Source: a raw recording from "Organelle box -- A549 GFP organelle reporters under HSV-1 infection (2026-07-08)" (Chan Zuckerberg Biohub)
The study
Live A549 human lung adenocarcinoma cells, each well carrying one GFP-tagged organelle marker, are left uninfected or given mCherry-tagged herpes simplex virus 1 (HSV-1) at MOI 3 and imaged on a spinning-disk confocal every 3 h.

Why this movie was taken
It is one of 32 infected fields (wells B2, C2) with this marker, alongside 18 uninfected fields (A2, D2); it was not chosen for what it shows. This is well C2, with virus added. Top left: GFP-tagged TOMM20 (mitochondrial outer membrane), a maximum projection that may not span the cells' whole depth. Top right: label-free phase reconstructed from brightfield, one plane. Bottom left: the virus's mCherry, which fills infected cells, one plane. Bottom right: Hoechst (DNA), one plane. Seven frames, at 0, 3, 6, 9, 12, 15 and 18 h after virus addition; 0.351 µm per pixel. Fluorescence is shown at fixed contrast with gamma 0.7; the brightest parts can saturate. There is no correction for bleaching, drift or focus, and cells can move, divide or detach unseen between frames.

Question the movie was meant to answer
What happens, if anything, to mitochondria, nuclei, cell shape and viral mCherry signal over 18 h after HSV-1 is added, and when?

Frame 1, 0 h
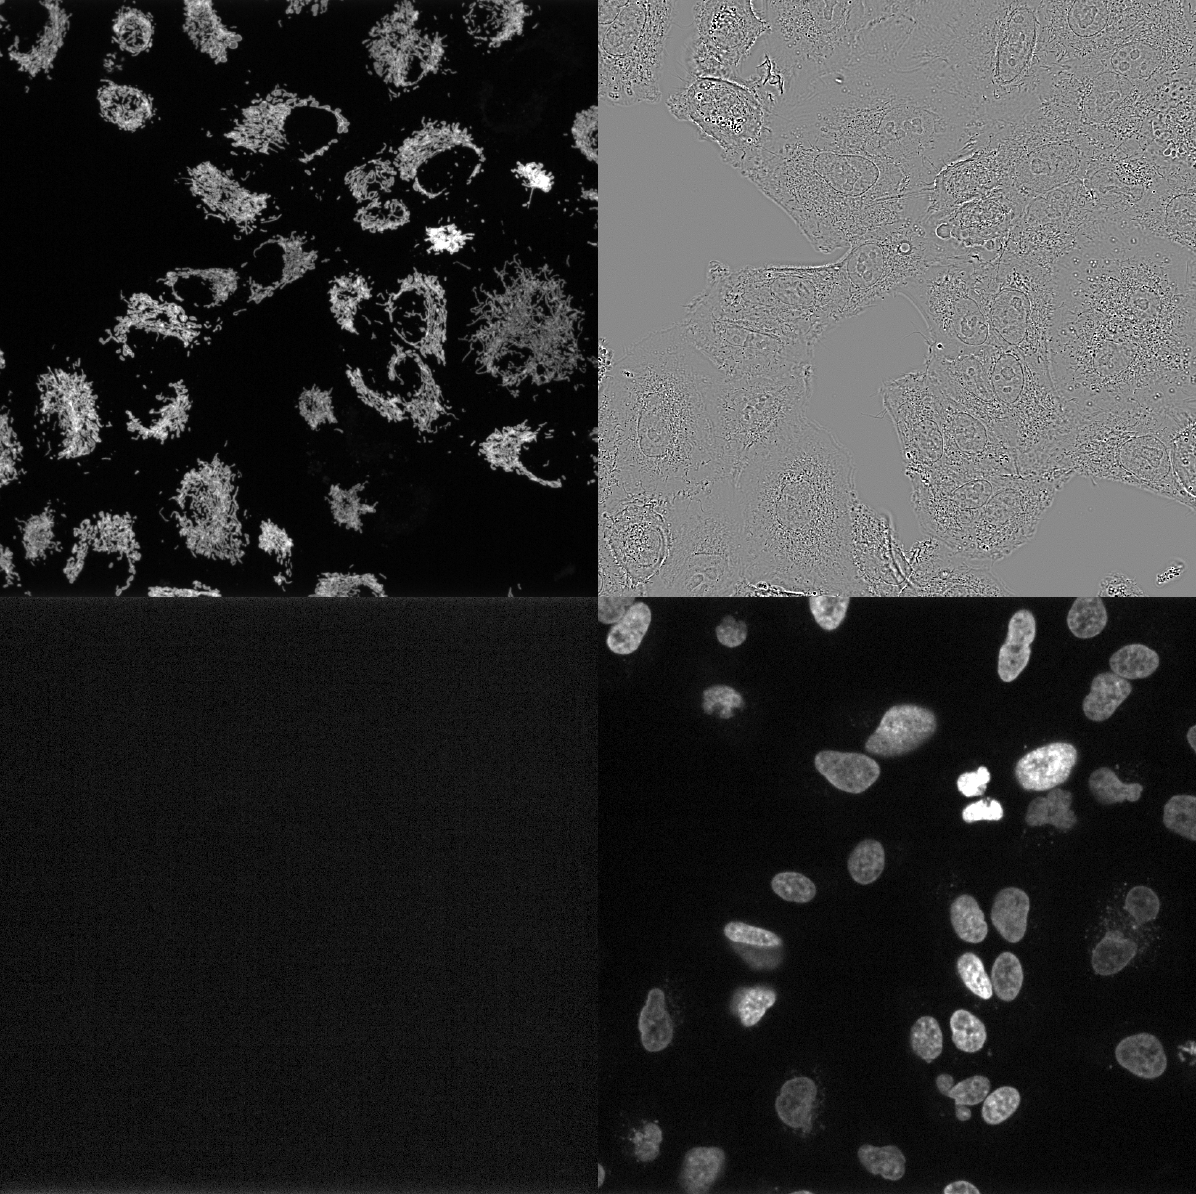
A549 cells are flat, motile epithelial tumour cells whose mitochondria continually fuse, divide and travel along microtubules. TOMM20-GFP marks the outer membrane of these organelles. HSV-1 normally enters by membrane fusion, sends its capsid along microtubules to a nuclear pore, then transcribes and replicates its DNA in the nucleus, forming compartments that push host chromatin aside. The experiment asks whether and when mitochondria, nuclei and cell shape change as viral mCherry accumulates.

At virus addition, infection has no visible footprint. The mCherry panel holds only background, as expected before viral gene expression; this cannot show whether particles have bound. The cells are spread in a patchy sheet with open gaps, and most labelled ones carry threadlike mitochondria massed around or beside the nucleus. One very large cell, apparently with two nuclei, spreads its network toward its edges. Several cells show little or no TOMM20-GFP, so mitochondria can be followed only in a subset.

Most nuclei are smooth ovals with textured chromatin. Two adjacent, intensely Hoechst-bright bodies, each beside its own mitochondrial cluster, are probably daughters finishing mitosis, though dying cells are possible. Lobed nuclei, small nuclear fragments and a few compact, bright mitochondrial clusters already exist, so these features alone cannot later be attributed to the virus.

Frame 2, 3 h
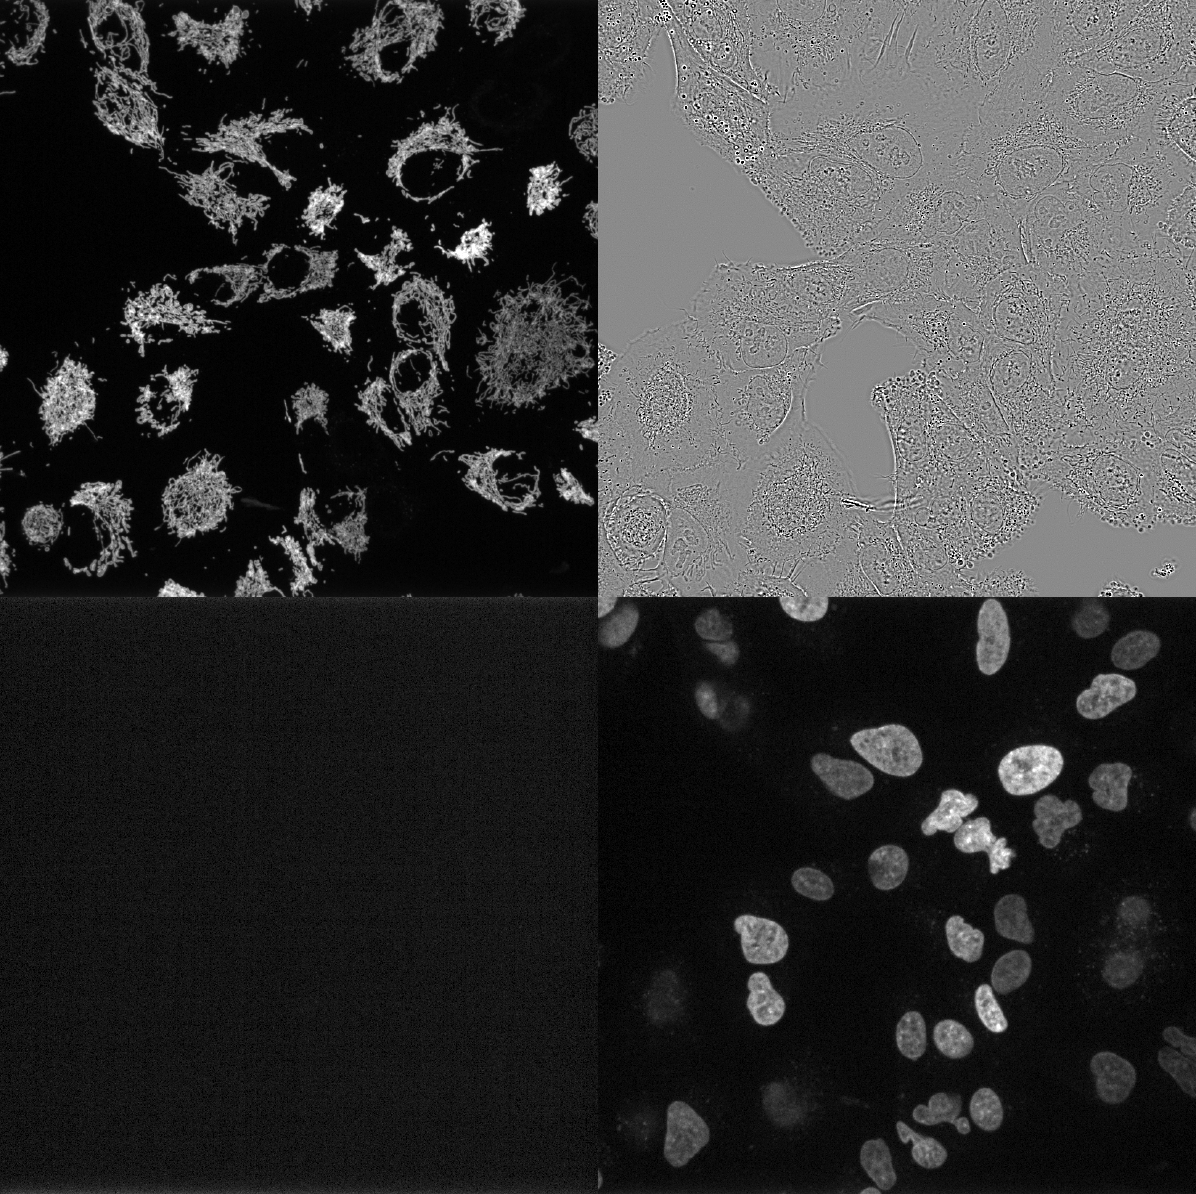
By 3 h the cells still show no sign of productive infection: mCherry remains at background. In another HSV-1 mCherry time-lapse, reporter onset was detectable from about 1 h and typical near 4 to 6 h (PMC5671993), so the virus may be ahead of a reporter that must be expressed and matured before it shows.

The two Hoechst-bright bodies have become larger, dimmer, textured lobed nuclei, each beside a mitochondrial cluster. This supports the mitosis reading, with daughters decondensing chromatin, rather than cell death.

Mitochondria in many cells now form longer, more separable threads, some arching around the nucleus; connected pieces average about 17 µm, up from 14 µm. Two other fields given virus lengthen in the same way, while three uninfected fields do not, so this may be an early response to infection rather than ordinary spreading. HSV-1 elongates mitochondria in other cell types (PMC11045090, PMC9262197). Fewer fission events, more fusion or stretching along microtubules could each do it. Nothing suggests fragmentation or collapse. The sheet is also migrating: compact cells at its edge have flattened, and cells now bridge the foot of the central gap. Blurred nuclei, including the giant cell's pair, probably sit outside the Hoechst plane.

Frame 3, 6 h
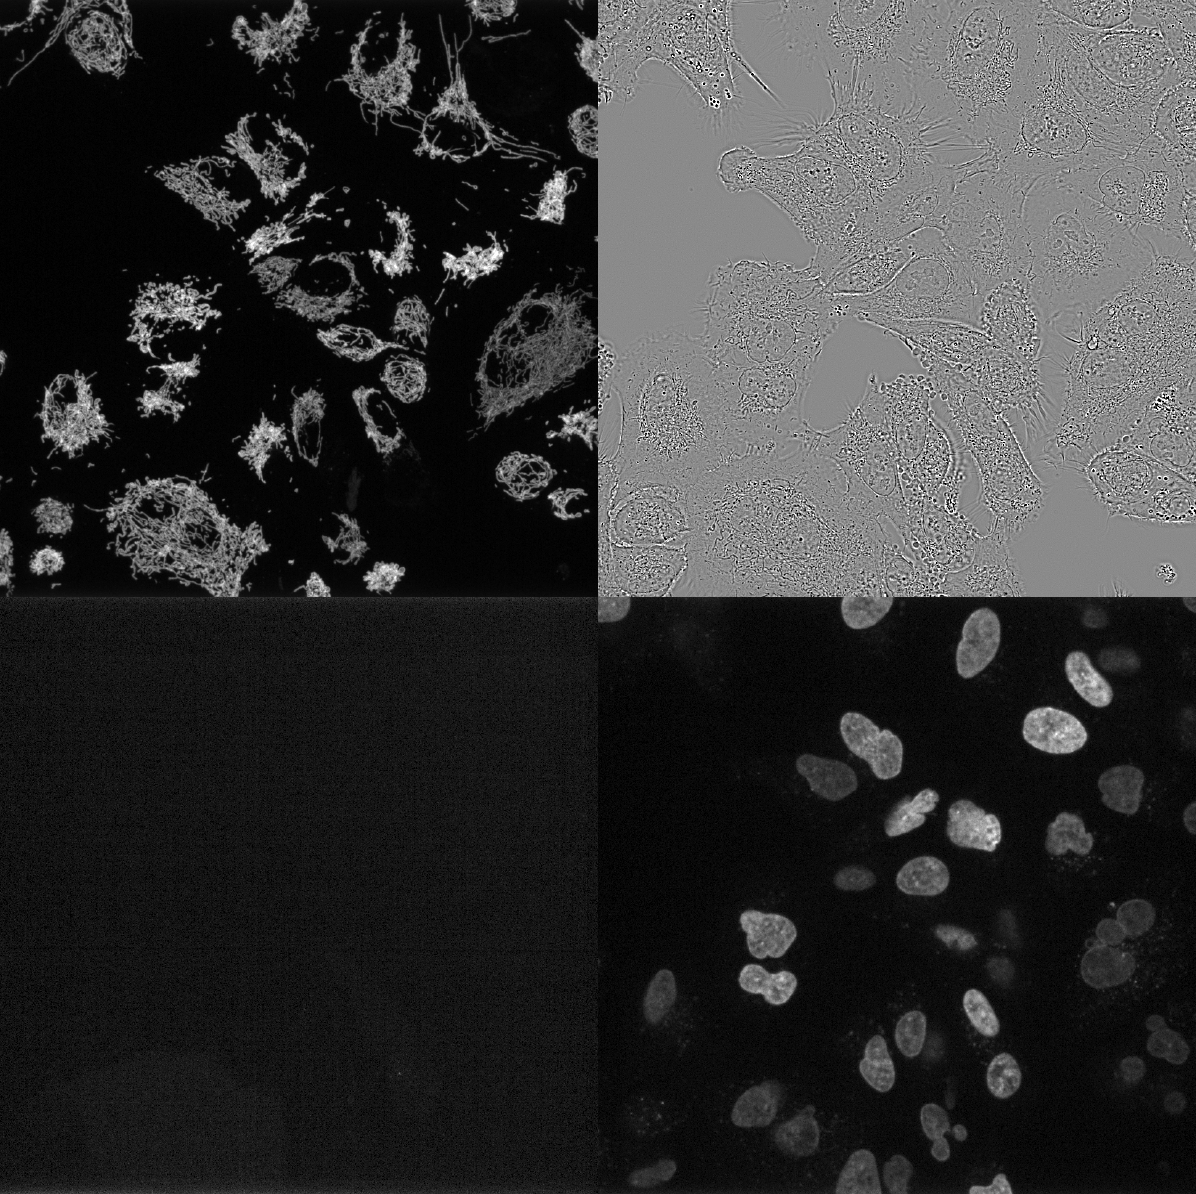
Productive infection is starting to show, in two cells. A faint mCherry haze with a definite edge fills the broadly spread cell near the lower left edge of the sheet, and a weaker one, about half as strong, fills an elongated cell beside the central gap. Other cells, including the broad cell's neighbour just above it, remain at background. These two have begun accumulating viral reporter first, perhaps because more genomes reached their nuclei.

The broad cell's mitochondrial network is wide, threaded and surrounds two nuclei, where two smaller networks lay before. The cell may have flattened, overlapped a neighbour or fused with it; 3 h sampling cannot decide.

Elsewhere mitochondria stay threadlike and long: they stretch into long processes in one spreading cell and form cages around nuclei in compact ones. This lengthening is absent from uninfected fields, and it occurs here in cells without detectable mCherry. The giant cell's nuclei have come into focus as several rounded bodies, so "two nuclei" may undercount. Fine spikes at cell margins and new gaps mark local retraction; uninfected sheets are closing their gaps at this age, so early infection is a likely contributor. Most nuclei keep textured chromatin, without clear displacement to the rim.

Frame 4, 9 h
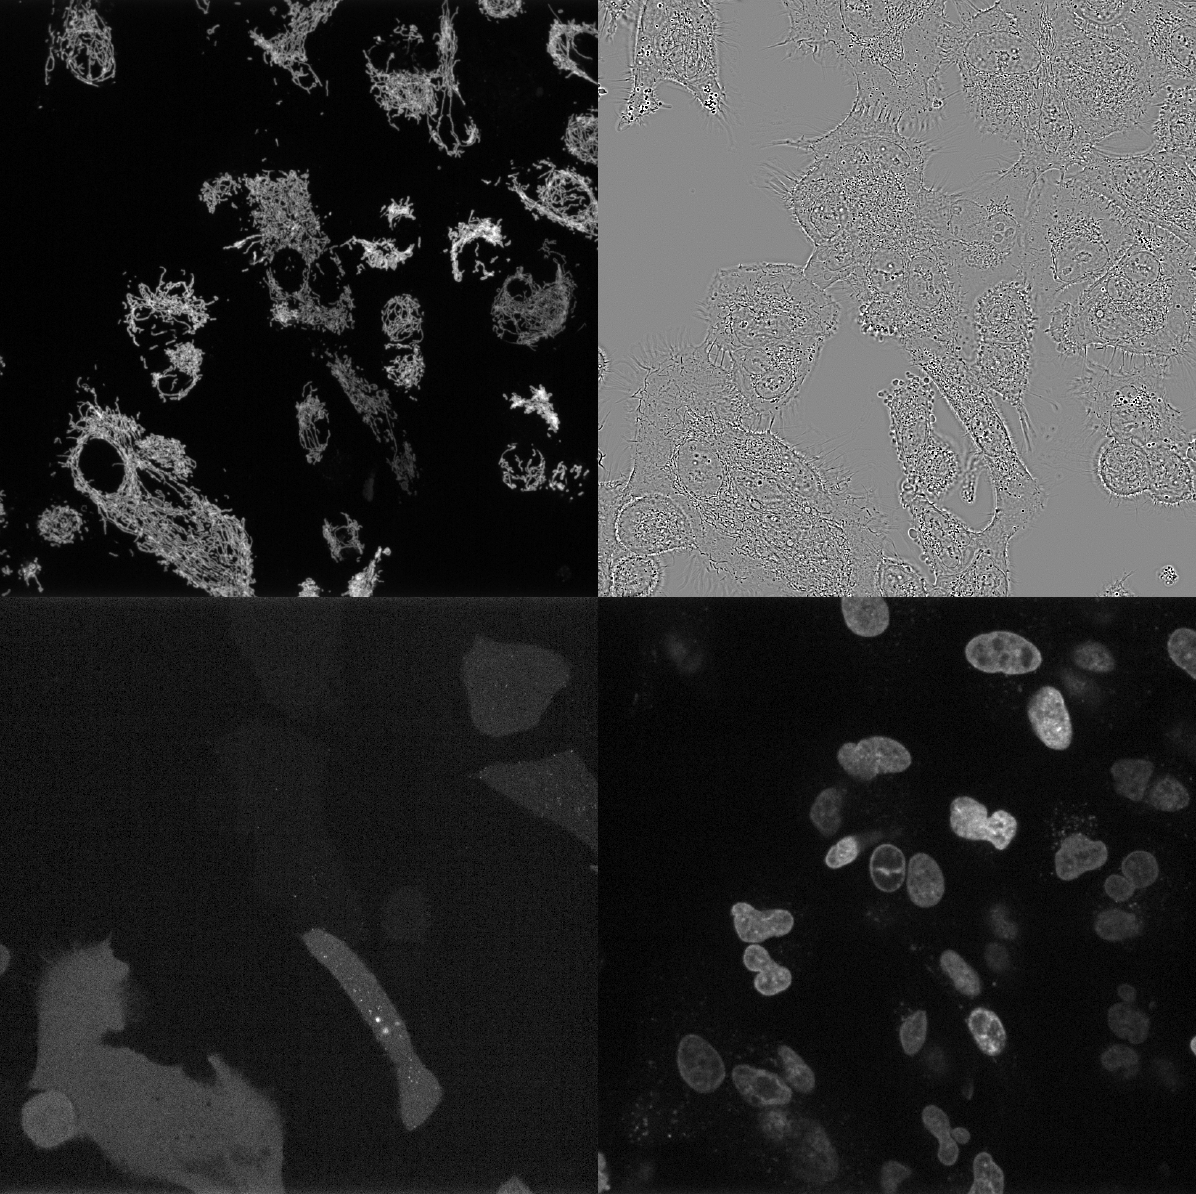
Productive infection is now clear but asynchronous. Viral mCherry fills the first broad cell, a rounded neighbour, the elongated cell and two cells near the upper right; central cells share a very faint level and many others remain at background. Genome dose, or how soon each genome became active, probably sets this spread.

The earliest region has probably become a syncytium. The neighbour above it was negative at 6 h, with its own nucleus, mitochondrial network and visible edge. That territory now carries the same mCherry level as the first cell, the border is gone and one mitochondrial network runs through both. Independent infection to an identical level is possible but less likely.

Some nuclei are reorganising. In a faintly positive central cell, Hoechst marks a thin rim and a bar across a dark interior, as expected when replication compartments expand and press chromatin aside. An upper-right nucleus has several enlarged dark pockets although its cell is still mCherry-negative, so nuclear change can precede visible reporter. One of the elongated cell's two nuclei is patchy, with mCherry puncta over it, of unknown nature.

Mitochondria remain threadlike in positive cells, even long and aligned, so viral expression precedes obvious fragmentation. The giant cell's network has contracted to roughly half its 6 h area without detectable mCherry, so shape change alone does not mark infection.

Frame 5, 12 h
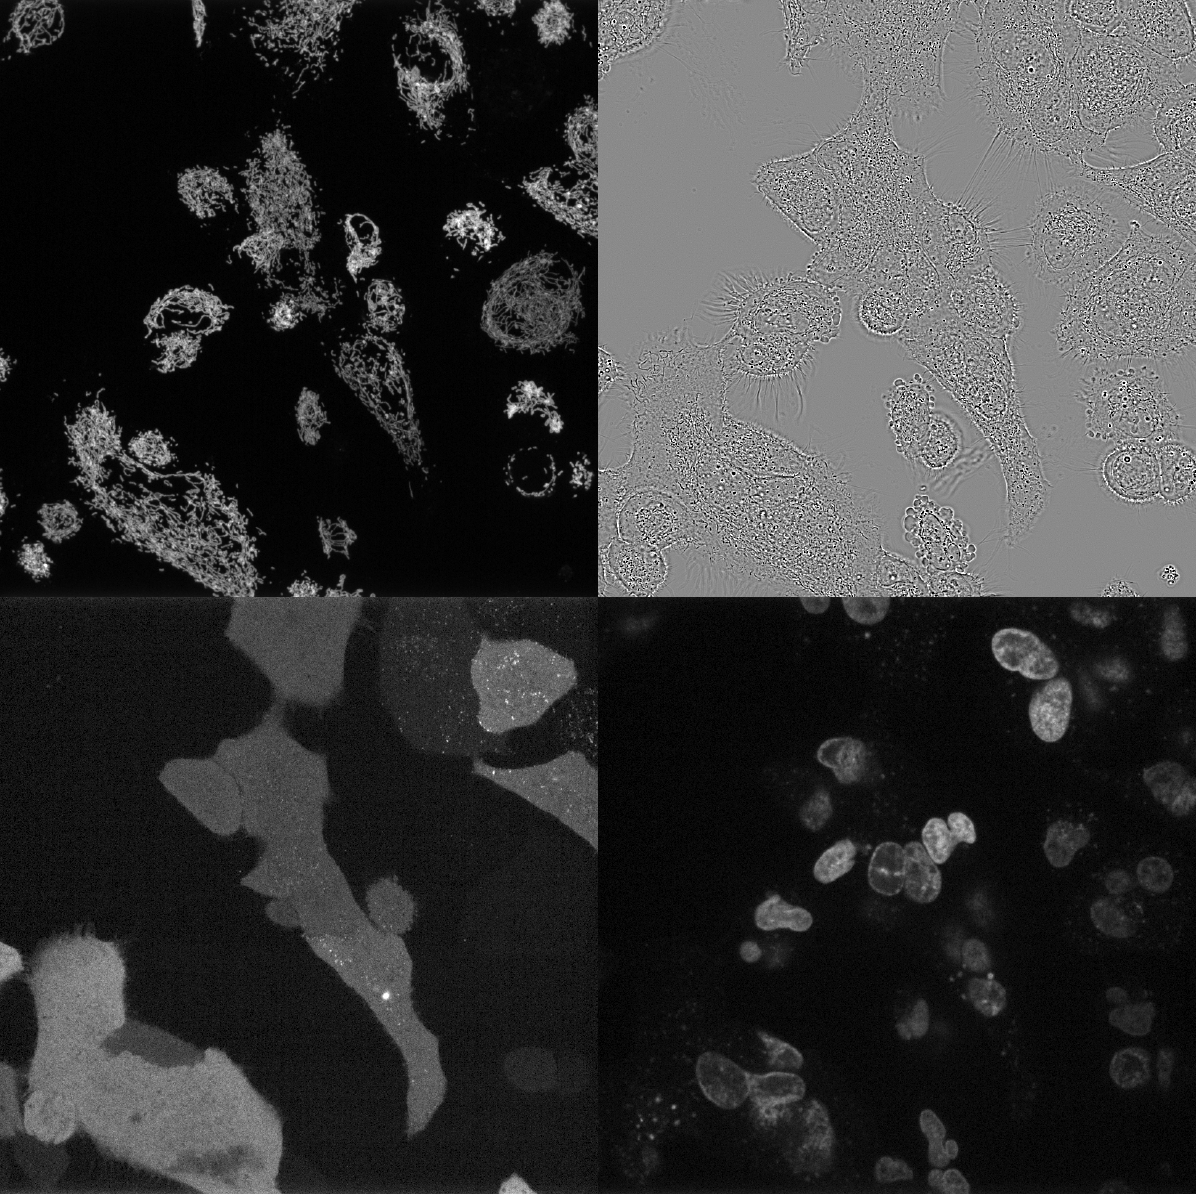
Viral gene expression is now spreading through the sheet while staying asynchronous. The central cells, barely positive at 9 h, have filled with mCherry to one even level around several nuclei, the earliest region has brightened further, and a dimmer cell now shows in its notch. The sharp border of that notch cell argues against free cytoplasmic mixing there. Within the bright region the nuclei have drawn together, as a syncytium would gather them. Puncta have multiplied in an upper-right cell and appear in its faint neighbour; they could be viral assemblies or vesicles.

More nuclei in positive cells show Hoechst-rimmed, darker interiors, consistent with growing replication compartments. In the earliest region, the long aligned mitochondria have become shorter, less ordered pieces, probably through fission or loss of microtubule-based alignment, and the field as a whole turns from lengthening to shortening. A faintly positive round cell has a beaded perinuclear ring, so remodelling does not simply track mCherry level. The giant cell's network is spreading out again.

Several cells beside the gaps bleb with mCherry still at background; some carried smaller blebs at 9 h, and one has now rounded up with large ones. Stress, death or infection blocked before reporter expression are all possible. Free space keeps growing as cells retract, whereas uninfected sheets have nearly closed.

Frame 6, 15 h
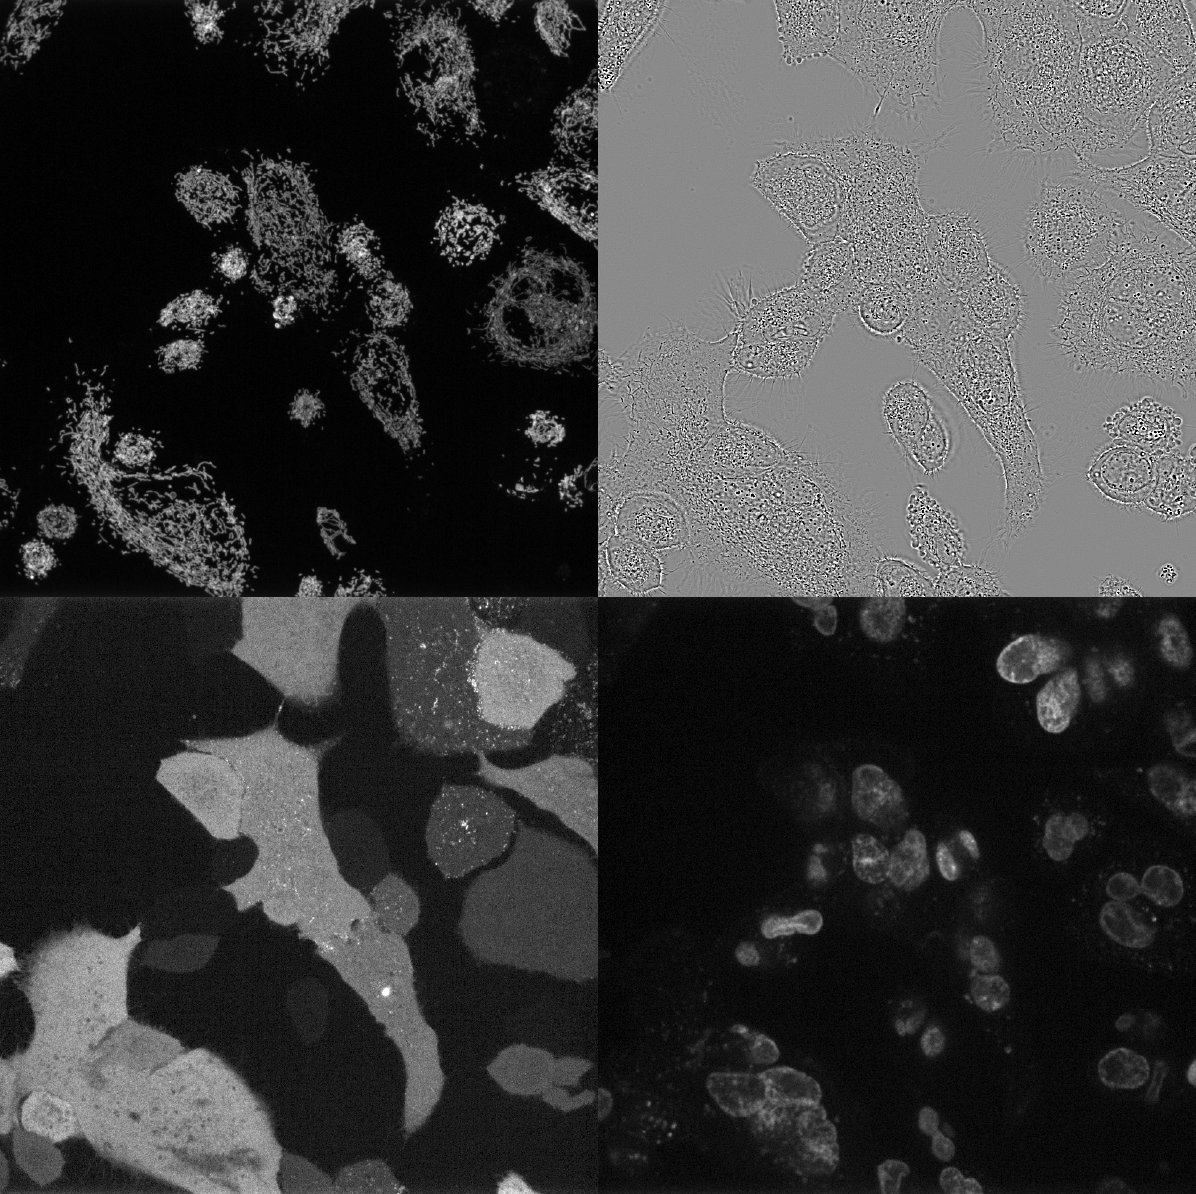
Viral gene expression has now reached most of the sheet, including late starters. The giant cell, its rounded neighbour and rounded cells at the lower right have clear mCherry, and compact cells bordering the central ones are faintly positive, while the central cells are much brighter. The giant cell's network has regained its 6 h area, so its contraction was temporary and cannot be pinned to infection.

A cell that blebbed at 12 h is now smooth and faintly mCherry-positive, so its blebbing was reversible and probably not death. Sharp intensity steps between the central cells and their dimmer neighbours argue against free mixing across those borders. Puncta line several contacts; HSV-1 delivers virions to cell junctions in other work (PMC8704881), but their identity here is a guess.

Mitochondria have become granular clusters in several compact, weakly positive cells that carried threads at 12 h, which suggests fission. The earliest, brightest region has also moved further toward short pieces, though some longer threads and a dense band along its flank remain. The giant cell's mitochondria leave clear spaces around rounded, Hoechst-rimmed nuclei, consistent with chromatin margination. One broad intercellular bridge has thinned to a strand as cells retract.

